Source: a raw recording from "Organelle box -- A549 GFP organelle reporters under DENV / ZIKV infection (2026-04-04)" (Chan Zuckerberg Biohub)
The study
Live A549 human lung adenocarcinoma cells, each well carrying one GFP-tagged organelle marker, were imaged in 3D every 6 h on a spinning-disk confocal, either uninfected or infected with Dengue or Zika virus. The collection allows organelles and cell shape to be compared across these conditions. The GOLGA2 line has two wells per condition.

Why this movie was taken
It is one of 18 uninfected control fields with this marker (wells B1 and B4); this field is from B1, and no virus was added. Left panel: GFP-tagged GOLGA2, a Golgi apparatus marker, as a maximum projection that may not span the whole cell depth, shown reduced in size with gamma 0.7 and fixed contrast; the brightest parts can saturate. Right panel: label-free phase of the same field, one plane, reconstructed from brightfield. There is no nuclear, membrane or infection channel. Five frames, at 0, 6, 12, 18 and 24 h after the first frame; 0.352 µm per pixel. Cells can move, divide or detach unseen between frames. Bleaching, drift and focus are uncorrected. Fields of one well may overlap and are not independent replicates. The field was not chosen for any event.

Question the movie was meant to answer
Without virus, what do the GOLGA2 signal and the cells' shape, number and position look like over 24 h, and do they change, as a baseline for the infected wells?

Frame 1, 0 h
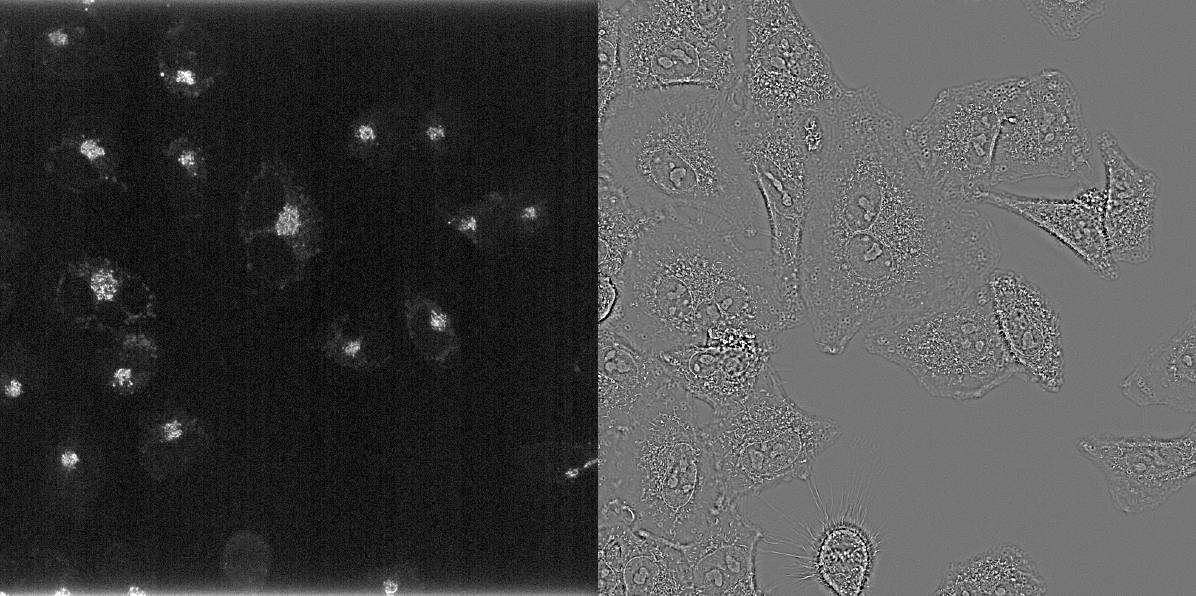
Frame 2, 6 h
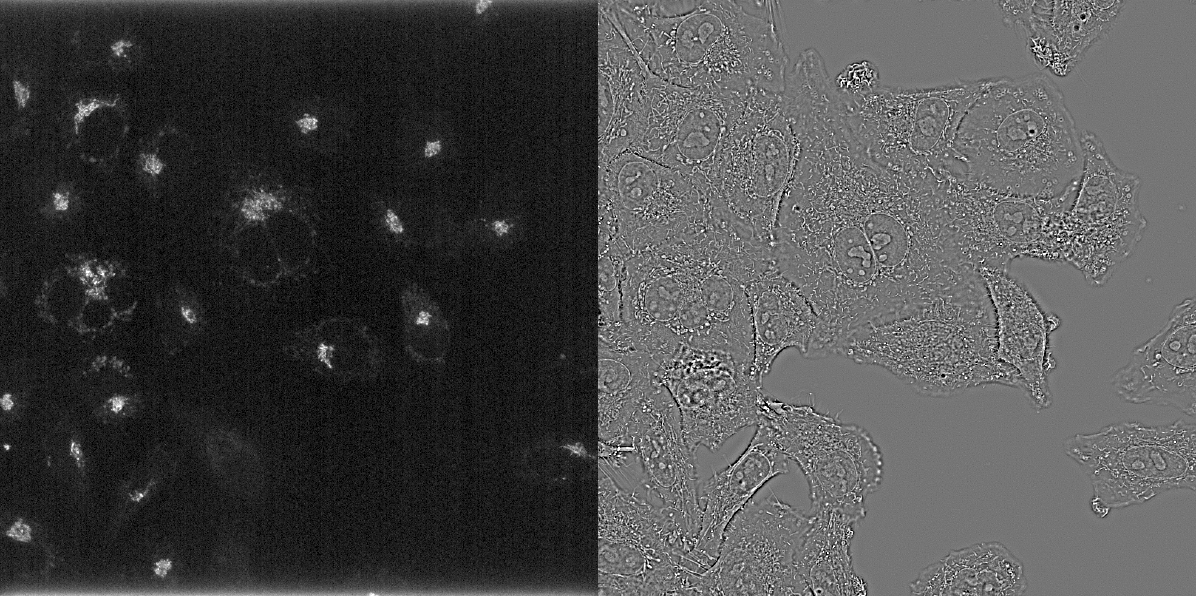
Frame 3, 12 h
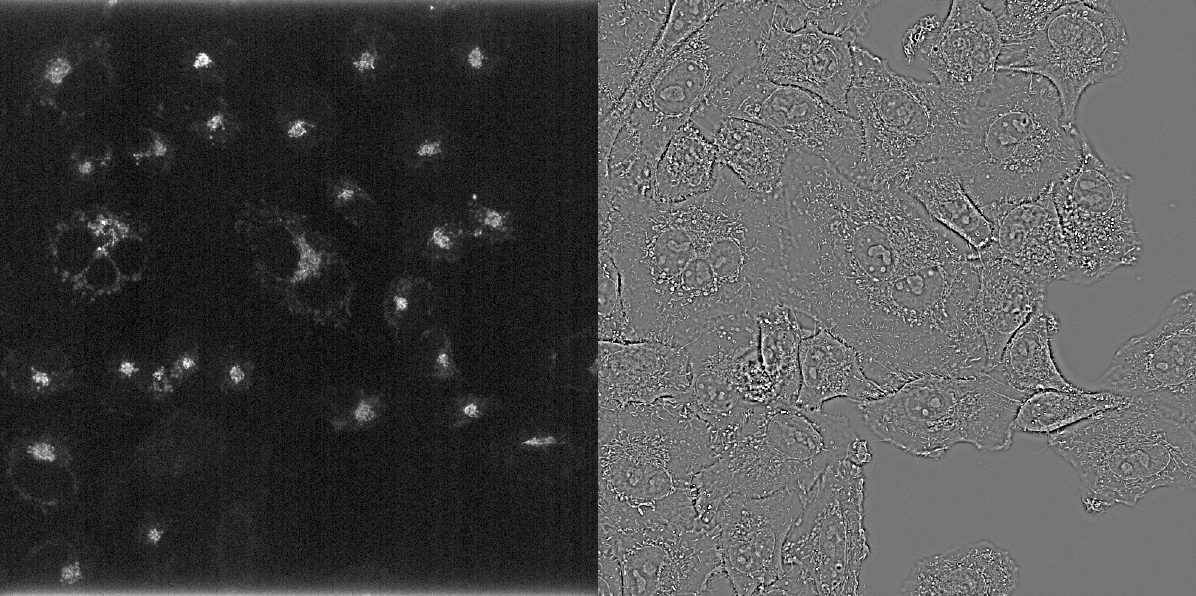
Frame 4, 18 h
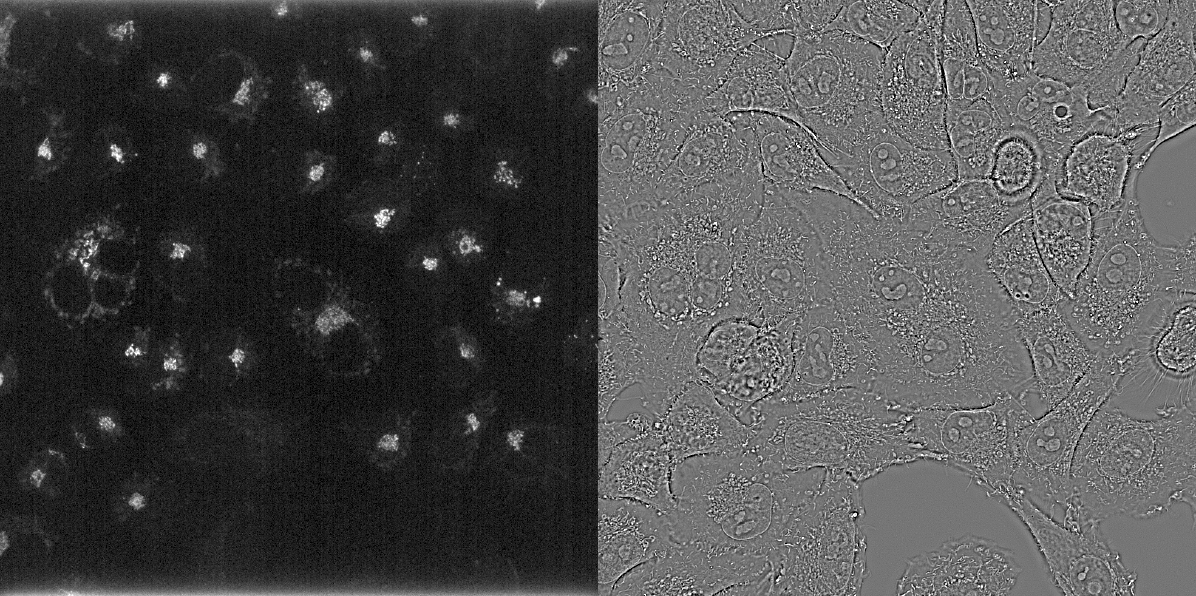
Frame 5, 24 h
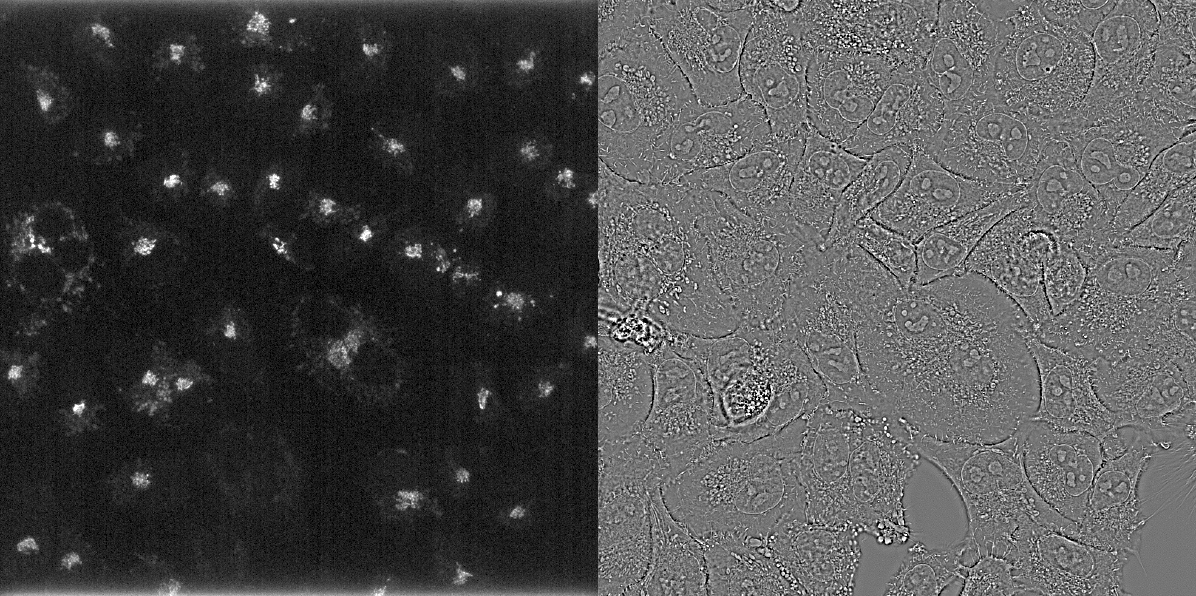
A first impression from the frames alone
Two giant cells in one field diverge in Golgi cohesion: the binucleate cell keeps one cluster, the trinucleate cell opens into a network. Seen: both giants start with one compact GOLGA2 cluster near the junction of their nuclei. By 12 h the trinucleate cell's cluster has opened into strands and clumps, and it stays loose to 24 h. The binucleate cell keeps one dense mass. Known: dynein and centrosomal microtubules gather Golgi stacks. Inference: extra centrosomes may cluster less well with three nuclei, or dynein may be shared among several nuclear surfaces. With one cell of each kind, a link to nuclear number is only a hypothesis. It also warns that loosened Golgi occur without virus.

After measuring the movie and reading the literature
Golgi loosens in one giant cell, not another
In one uninfected field, a giant cell with three nuclei loosened its compact Golgi over 6 to 12 hours and kept it looser to 24 hours while a neighbour with two nuclei kept one dense mass, but with one cell of each kind nothing shows that the number of nuclei is the cause.

The tests that would explain this finding are missing: there is no cell-cycle or centrosome label, no 3D stack, and my attempt to measure nuclear growth failed. What follows is a description of two cells.

One uninfected field holds a trinucleate and a binucleate giant A549 cell. At 0 h each has one compact GOLGA2 mass between its nuclei. In the trinucleate cell (1 of 1) the mass is looser by 6 h and divided by 12 h at most settings, and it stays looser to 24 h. Across 60 mask and threshold variations its largest piece falls from 1.00 to 0.47-0.74 of the bright area, and dim Golgi signal around the nuclei grows from 90 to 138-171 square micrometres. In the binucleate cell (1 of 1) the largest piece stays at 0.98-1.00 and the dim area does not rise above its starting 131.

Several measurements weaken the contrast. At 6 h the pieces merge under mild smoothing, and at 12 h under stronger smoothing. The bright part spreads about equally in both cells, to 4.7 and 4.4 micrometres. The binucleate mass splits in two at 24 h under a strict threshold. A bright core persists in the trinucleate cell, so 'opens into a network' overstates it. A maximum projection could create or hide gaps; whether the ribbon is broken is untested. Field-wide focus or bleaching is unlikely because most of 441 isolated clusters stay single.

The link to nuclear number is not supported. Of two bright binucleate cells scored in the uninfected movies, one, in the other well, is compact for 18 h and opens at 24 h, its lobes joined by dimmer signal. The only other trinucleate cell noticed was too dim to score. A few control cells that appear mononucleate show Golgi crescents or partial rings.

Ordinary interphase variation is the likeliest reading, about 40%. The nearest opened paper, PMC7290758, shows RPE1 Golgi compact in G1 and spreading along the nuclear envelope in S and G2. Applying this here is inference, and the looser state lasting to 24 h with no division seen speaks against a normal S/G2. Geometry and projection come next, about 30%: the outer nuclei do not separate as the mass loosens, but the other nuclear distances rise at 18 h.

The dataset has no paper and its record does not mention this. No study scoring Golgi cohesion against nuclear number was found in open-access titles and abstracts. What remains is modest: 5-9% of automatically found isolated clusters per frame in uninfected movies score as four or more pieces (that set may include mitotic or dim cells), so a loose Golgi alone is not evidence of infection.

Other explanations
1. Geometry and projection, about 30%. A mass in the notch between three moving nuclei could be stretched or tilted so that the maximum projection shows gaps. For: the core follows the notch; gaps shrink with smoothing. Against: outer nuclei do not move apart when it loosens (L-R centre distance 20.4/18.4/17.3/19.4 um at 0-18 h, hand-placed), while the binucleate nuclei separate more (19.7/11.8/17.0/28.1/26.7 um) without breaking the mass. The two smaller distances do rise at 18 h (12.3 to 16.6 and 9.9 to 14.1 um), which favours this rival late on.
2. Nuclear number or extra centrosomes, about 10%. For: this one pair. Against: the B4 binucleate cell. Centrosome-depleted RPE1 spread their Golgi normally, but that does not test extra centrosomes.
3. Stress from the refractile body beside the trinucleate cell, about 10%. For: contact or proximity. Against: flat cell, nuclei look intact. Untested.
4. Focus, bleaching, noise or threshold, about 10%. Against: mask and threshold sweep, other cells compact. For: the piece count at 6 h does not survive smoothing.

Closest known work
PMC7290758 (opened in passages) is the nearest. Same: unperturbed human cells, compact Golgi spreading around the nucleus over hours. Differs: RPE1; no multinucleate cells in the passages read; the spread there leads to mitosis. Left as new: only that one trinucleate A549 cell loosened and stayed looser to 24 h while one binucleate neighbour kept a mass.
PMC10941482 (not opened; abstract): G2 Golgi unlinking; forcing mitosis with an intact ribbon gives binucleate cells. Related, other direction of cause.
PMC6199859 (not opened; abstract): A549 form multinucleate giants under staurosporine; abstract does not mention Golgi.
PMC7725499 (not opened; abstract): AKAP6/AKAP9 tether Golgi to nucleus in cardiomyocytes; AKAP6 also needed for the nuclear-envelope microtubule centre in osteoclasts. Different cells.
No paper scoring Golgi cohesion against nuclear number was found (open-access titles and abstracts only).

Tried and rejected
My earlier draft said opening is 'already clear at 6 h'. Withdrawn: at 6 h the mass is looser but its pieces vanish with mild smoothing.
Nuclear area as a cell-cycle proxy: ellipse fits jumped by tens of per cent between seeds or frames; inconclusive.
Whole-cell radius of gyration (6.4 to 10.5 um) is sensitive to the 0 h mask and to a neighbour in the binucleate 12 h mask; the bright-part value shows little difference.
B4 trinucleate cell: two nuclei visible at 0 h, three from 12 h, GFP dim with no dense cluster; not scorable.
Dim giant in B1 field 8: nuclear number unclear, signal weak.
Large mononucleate cell in B1 field 8: modest loosening at 18-24 h, identity by eye.
Infected fields: loosened Golgi in some cells, confounded by infection, not counted.

